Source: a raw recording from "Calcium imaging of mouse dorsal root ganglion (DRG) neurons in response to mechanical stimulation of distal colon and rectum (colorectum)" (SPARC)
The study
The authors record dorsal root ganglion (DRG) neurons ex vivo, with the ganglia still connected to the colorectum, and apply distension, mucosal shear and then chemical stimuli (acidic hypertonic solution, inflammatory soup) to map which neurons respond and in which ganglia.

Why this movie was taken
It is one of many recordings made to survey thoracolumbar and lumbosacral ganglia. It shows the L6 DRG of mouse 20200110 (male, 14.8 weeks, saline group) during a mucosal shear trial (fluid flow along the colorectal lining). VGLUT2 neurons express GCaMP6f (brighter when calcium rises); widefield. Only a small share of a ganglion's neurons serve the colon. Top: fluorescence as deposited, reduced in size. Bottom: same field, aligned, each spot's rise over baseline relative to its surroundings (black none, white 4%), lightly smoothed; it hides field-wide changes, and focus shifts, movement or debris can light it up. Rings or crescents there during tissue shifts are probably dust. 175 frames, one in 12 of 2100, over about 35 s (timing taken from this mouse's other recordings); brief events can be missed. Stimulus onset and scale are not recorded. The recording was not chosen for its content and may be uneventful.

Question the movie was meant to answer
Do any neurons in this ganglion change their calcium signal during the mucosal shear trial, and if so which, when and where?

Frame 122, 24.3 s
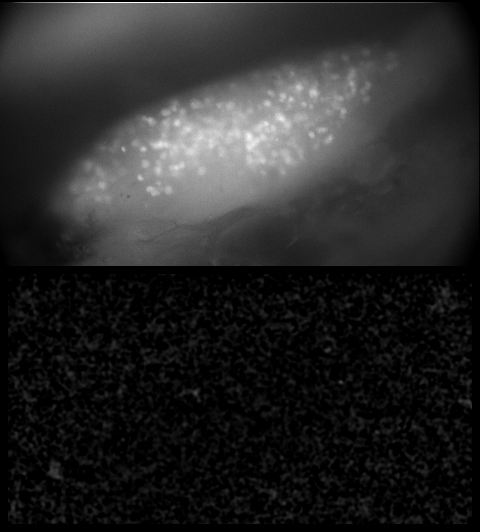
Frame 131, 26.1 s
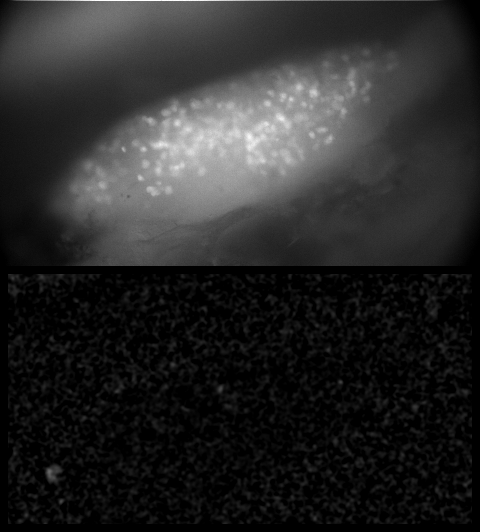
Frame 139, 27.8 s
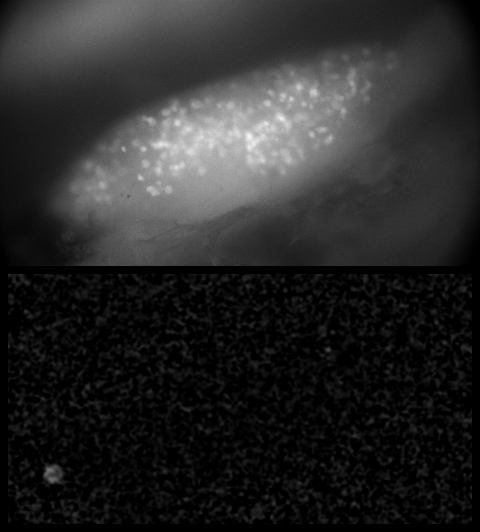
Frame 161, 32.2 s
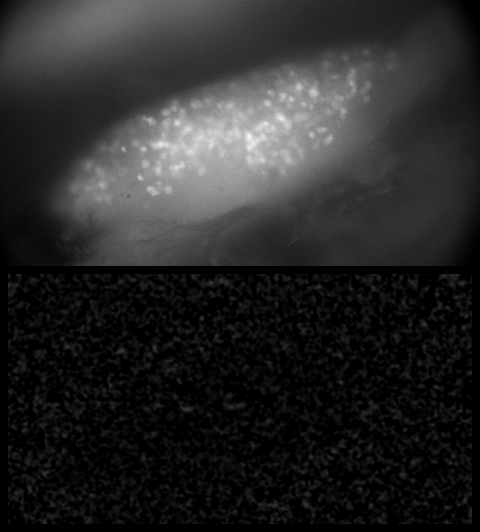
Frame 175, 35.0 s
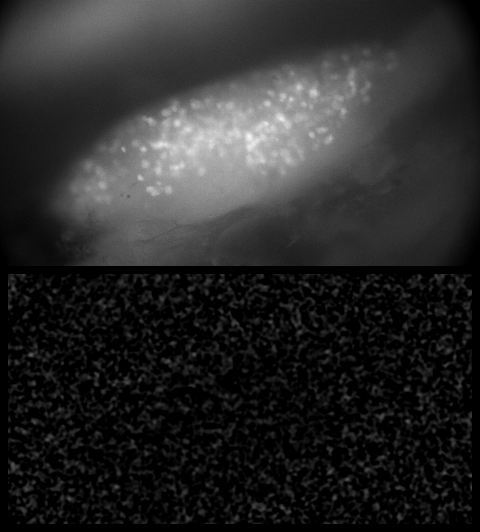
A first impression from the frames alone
One deep neuron probably gives a strong, isolated calcium rise late in the shear trial. Seen: the patch brightens from about 25.1-25.7 s, peaks near 26.8-27.6 s at about 5% by the notes, keeps one place, and fades by about 31.4 s. Neighbouring somata stay flat. It keeps rising after tissue jitter stops (about 26.2 s), while the mid-ganglion dust marks go dark, and it does not jump at the 27.8 s tissue step. Established: a spike train admits calcium faster than a soma clears it, giving a rise over about a second. Inference: this is a colorectal afferent driven by flow or its end. It is the only soma-scale change that clearly outlives the movement. Stimulus timing is unrecorded, and the same site brightens with movement in the distension trial.

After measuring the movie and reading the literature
Deep ganglion neuron brightens as colon stimulus stops
In one recording of a mouse sensory ganglion still wired to the bowel, one out-of-focus spot, most likely a nerve cell, brightens once for several seconds as the tissue shaking during the flow trial ends, and its outline is offset from the glow seen at almost the same place during bowel stretch.

First, the limits. This is one event in one trial. No valve times, repeat trial or nerve block exist here, so its cause is untested. One test came out against a general "off" cell: the late source does not rise at the end of any of 4 distension steps.

What is seen: a blurred spot at the tapered lower end of this L6 ganglion rises from about 24-25 s, peaks at +3.5% at 27.3 s, is half gone by 30.8 s and nearly gone by 33.6 s. On a grid it scores 2.66%, against 0.43% elsewhere. It is present in the deposited fluorescence, so our rise-over-baseline panel did not create it.

It behaves like calcium in a cell. Dust gives paired bright and dark crescents; the spot has no dark partner. In the shear movie dust follows displacement (r 0.89) and the spot does not (r 0.17), and the spot is brightest with the tissue back within 0.4 px. Its width, about 1.5 times that of in-focus somata, fits a defocused neuron. Single-spike transients here last about 1.3 s, so several seconds of firing is a fair inference.

A smaller rise, missed by the first reader, occurs at 5.5-9.5 s, soon after shaking begins. The late footprint is offset from it by 2.6+-1.0 and 1.8+-0.4 px in the same stack, and from the distension footprint by 4.9+-0.4 and 2.7+-0.5 px; null pairs give 0. A one-source movie injected at 209 quiet sites matched the observed second component at 3. Two overlapping deep sources are therefore likelier than one, at about 70%. Against this, both templates fit the early rise, the mid-shear offset is not significant in y, and a deep cell may move relative to the surface. Source A, which brightens in 4 of 4 distension steps, scales almost linearly with displacement and falls no later than the slowest of six dust sites, so for A movement is not excluded.

The late component takes off at 25.74 s, the last displaced frame. An end-of-flow response, a pressure change, or chance would all fit. Two of 2 other shear movies show seconds-long transients at varied times, one already present at time zero.

The nearest paper, PMC7991386, reports shear- and distension-responsive L6 neurons as classes; in passages read, nothing on firing when flow stops. What is left as new is the timing of one event. It is probably an ordinary responder; full-rate data with valve times and repeated, refocused trials would decide.

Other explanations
1. Dust or movement artefact for the late event (about 5%). For: the region brightens while tissue moves. Against: peaks with displacement under 0.4 px, ignores the 27.8 s step, no dark partner. For source A movement is NOT excluded: its size per px of displacement is nearly constant over 4 steps (0.098, 0.108, 0.079, 0.079), and its half-fall after step 4 (28.76 s; displacement 28.15 s) is matched by one of six dust sites (28.15-28.76 s), so the lag I cited earlier does not discriminate.
2. Slow focus drift (about 4%). For: the sharpness measure is low at 26-27.6 s and no independent focus marker exists. Against: it jumps at 27.8 s with no change in the patch, and nothing else in the ganglion changes.
3. One cell, not two (about 30%). For: shifting the maps raises the match to 0.83-0.92, both templates fit the early rise (0.24 and 0.30), the mid-shear offset is not significant in y, a deep cell may move relative to the registered surface, and registration was measured about 50 px away. Against: the within-stack offset and the rank test.
4. Spontaneous activity or chance timing (about 50%). For: T12 and T13 transients come at many times, one already high at time 0; no off-response to 4 of 4 distension ends; one coincidence only. Against: start at the end of shaking in an otherwise quiet ganglion.

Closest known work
Nearest: PMC7991386 (opened), same preparation and stimuli, shear-responsive and muscular-mucosal neurons reported as classes. PMC6513768 (opened, passages): 718 L6 colorectal afferents, 29% mucosal, 18.4% muscular-mucosal; typical shear response by caption in Fig. 3C; transients recover in 1-2 s. PMC6288476 (opened, passages): mucosal afferents are silent at rest, fire brief bursts to stroking, and ignore distension; the late event differs in lasting seconds after movement stops. PMC3791392 not opened (abstract opening only). Left as new: only the timing of one event and its offset from a neighbouring distension-linked source.

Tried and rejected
Not possible here: repeat shear trials, valve times, calcium-insensitive channel, full-rate data, nerve block, refocusing. Regression on displacement and sharpness cut the peak to +1.2% (R2 0.36 in main; 0.72 in distension, where the step-4 period was not analysed separately), because sharpness covaries with the event. Lag of the distension signal rejected as evidence. Weak-window centroids too noisy (SE 4-8 px). Exponential fit unphysical (tau 10.9 s, offset -4%). NMF gave a ring and a compact spot; not used alone. A check and a check scripts failed and were redone in a check. Two weak spots near (328,83) and (340,115) not pursued; the first matches a dust site. Searches for gut afferent off-responses found none on the point; not proof of absence.
Processing: the event is in the deposited fluorescence, so the bottom-panel projection and its smoothing did not create it. Keeping one frame in 12 hides spike detail and blurs onset to 0.2 s. The deposited stack appears already aligned to whole pixels (padding and 0.8 px wraps), which can shift faint edges, but not light one spot for 8 s.

